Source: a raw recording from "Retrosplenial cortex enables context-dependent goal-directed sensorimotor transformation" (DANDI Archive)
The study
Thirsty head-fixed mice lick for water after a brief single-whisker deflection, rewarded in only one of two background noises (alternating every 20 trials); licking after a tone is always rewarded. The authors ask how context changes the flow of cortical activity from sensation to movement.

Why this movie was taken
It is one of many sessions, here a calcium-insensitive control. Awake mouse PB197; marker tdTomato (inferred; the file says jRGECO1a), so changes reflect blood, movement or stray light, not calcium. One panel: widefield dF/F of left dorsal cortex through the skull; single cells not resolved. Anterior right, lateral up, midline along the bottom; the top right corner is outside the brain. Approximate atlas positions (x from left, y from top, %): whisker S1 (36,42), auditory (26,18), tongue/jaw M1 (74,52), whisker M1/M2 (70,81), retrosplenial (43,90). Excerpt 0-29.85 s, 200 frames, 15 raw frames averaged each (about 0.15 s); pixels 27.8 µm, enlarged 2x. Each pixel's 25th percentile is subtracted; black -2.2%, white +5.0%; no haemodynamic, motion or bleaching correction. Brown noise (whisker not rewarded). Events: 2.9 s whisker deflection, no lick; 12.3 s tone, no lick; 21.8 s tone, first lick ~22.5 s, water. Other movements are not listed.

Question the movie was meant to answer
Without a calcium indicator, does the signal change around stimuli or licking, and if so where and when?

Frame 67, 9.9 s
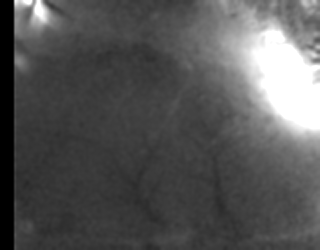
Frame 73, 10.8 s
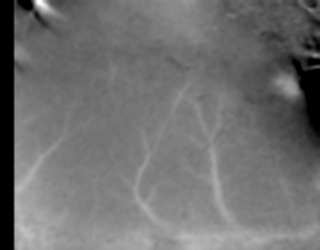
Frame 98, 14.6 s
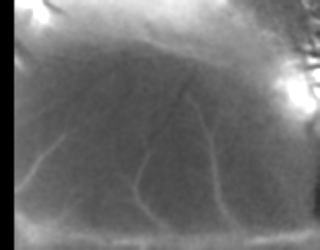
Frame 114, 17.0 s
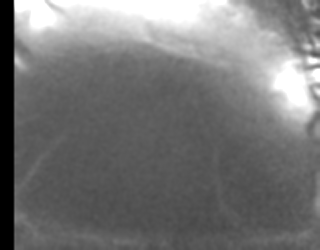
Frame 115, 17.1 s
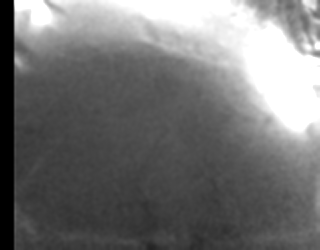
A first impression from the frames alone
Narrowing of the presumed artery comes just before veins turn dark, so dark veins may carry deoxygenated blood rather than more blood. Seen: each of the three brightest moments of the line (about 12.0, 19.6, 26.5 s) falls near or up to about 1 s before strong vein darkening (12.15-12.8, 19.5-21.8, 26.7-27.2 s). The line is also mildly bright during the dark-vein states at 9.9-10.2 and 24.3-24.6 s. It is dark at 4.3 and 14.4-14.6 s, when the veins are bright. Known: deoxyhaemoglobin absorbs orange-red emission more than oxyhaemoglobin does, so veins can darken without swelling. Inference: constriction may lower flow and venous oxygen, while dilation raises both, as in functional hyperaemia. The notes read veins by volume alone. A near-zero correlation at zero lag does not exclude this delayed link. Reversals within 0.15 s (21.9 s) are too fast for it, so a mechanical component must also exist.

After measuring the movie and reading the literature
Artery brightens before dark veins in one clip
In one 30-second blood-signal control clip all five bright peaks of an artery-like vessel came 0.15 to 1.5 s before a dip in vein brightness, but this order was no better than chance in three other clips, and whether oxygen-poor blood causes the dark veins could not be tested.

What could not be tested comes first: no second wavelength, vessel diameter, pressure or movement record exists here, so whether dark veins carry less oxygen is untested. What follows is timing.

The clip has no calcium sensor, so its vessel patterns are blood, motion or light. An anterolateral line and its lateral branch act as one unit (r=0.88), three draining veins as another (r=0.90-0.96), with little shared signal. Calling the line an artery is inference.

The reported order is present in this clip. Five of five bright peaks of the line precede a vein trough by 0.15-1.65 s, and six of nine troughs have such a peak, which no circular shift of 176 matched. The criteria were set after seeing the data, and one trough barely dips. Other measurements go against it. The line stays bright while veins are at their brightest; the 28.95 s trough has a dark artery; veins lead at 4.2 and 14.25 s. Lagged correlation reaches only -0.27 (p=0.093), or -0.41 after smoothing (p=0.127). Tissue- or shift-corrected correlations are stronger, -0.45, but near zero lag.

It does not repeat. Bright-then-dark order is at chance in all three other control movies tested (5 of 10, 1 of 4, 0 of 6). The same mouse's second clip shows the opposite sign, +0.58. PB196 and PB195 give the expected negative correlation (p=0.041, 0.005), but each from one dilation, whose removal weakens or reverses it.

The oxygen account also predicts delay along a vein. Upstream and downstream thirds of three veins change within about 0.01 s, although the method detects an imposed 0.3 s shift. Vein contrast can jump 0.57% in 0.15 s, usually with the tissue. A shared pressure or volume change fits better, but a 0.3 s sinus lag is unexplained, and oxygen changing in parallel everywhere would evade this test. In-plane shift accounts for only 19% of vein variance; depth motion is open.

The dF/F offset and 0.15 s averaging would not create an order between vessels, but the short excerpt, clipping in frames 85-86 and uncorrected motion limit it.

The passages read in the source use these mice only to show absent evoked activity. Nearest in print is PMC11931294, where large veins lose blood volume at locomotion onset before arteries gain it. New here is only an unreplicated order in one clip. Verdict: order partly confirmed in one of four movies; deoxygenation as its cause not supported.

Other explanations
(1) Constriction lowers flow, venous oxygen falls, veins darken. About 12% as main cause here, perhaps 25% as a slow minor component. For: 5 of 5 artery peaks followed by a trough; 563 nm excitation is sensitive to oxygenation (established knowledge). Against: not above chance in 0 of 3 other movies, opposite sign in the same mouse, no delay along veins, veins bright during bright-artery plateaux, some lags only 0.15-0.45 s, steps too fast.
(2) Dilation then venous washout (ordinary hyperaemia), or venous emptying to make space: plausible for single events in PB196 (about 16 s) and PB195 (about 1.6 s); about 40% for those, n of one each.
(3) In-plane shift or defocus: contributor. Shift proxy shares 19% of vein variance; defocus and depth motion are untested. FWHM 7-7.7 px for most bright and dark states (one 8.7 px) does not separate volume from oxygen.
(4) Chance plus flexible peak picking: about 25%; the event test passes but the correlation tests do not.

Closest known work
Nearest, PMC11931294 (opened in passages): in awake mice locomotion gives an early fall of total haemoglobin in large draining veins before the whisker-artery increase. Same: fast, class-specific vein change that can precede artery dilation. Differs: multi-wavelength reflectance, many averaged locomotion events, blood volume; no constriction-then-dark-vein order.
PMC6893036 (opened in passages): locomotion raises oxygenation in tissue, arteries and veins, partly even with dilation blocked. Differs: does not test artery calibre leading vein colour.
PMC12119086 (opened in passages): haemodynamic occlusion in GFP controls. Differs: GFP, two-photon and widefield.
PMC3556776 (not opened): complex haemodynamics in awake rats.
Left as new: only an artery-bright-before-vein-dark order in a single uncorrected clip.

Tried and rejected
First independent-component maps were blank from scaling, redone in a check. Regressing tissue out of veins gave r=-0.44 at 0 s and -0.46 at 0.15 s (window p=0.031, family p=0.17); removing the translation proxy gave -0.40 at 0 s, -0.45 at 0.3 s (no surrogate test). Both strengthen the opposition but near zero lag, which fits simultaneous opposite changes better than a 1 s transport delay. Artery to vein rate of change: -0.23 at -0.3 s, family p=0.024, i.e. vein fall slightly BEFORE artery brightening. Leave-one-episode-out r stayed -0.09 to -0.42 with no sharp lag. Width was uninformative. One misplaced PB196 vein mask was redrawn. Searches for abdominal-pressure brain motion gave nothing relevant.
Processing: dF/F with a per-pixel percentile offset cannot create vessel order, but it hides absolute contrast. Averaging 15 frames (0.15 s) hides finer lags and may alias breathing. The 30 s excerpt gives few events and was not chosen by me. Contrast clipping affects frames 85-86 in the 12.3 s event. Uncorrected motion remains.

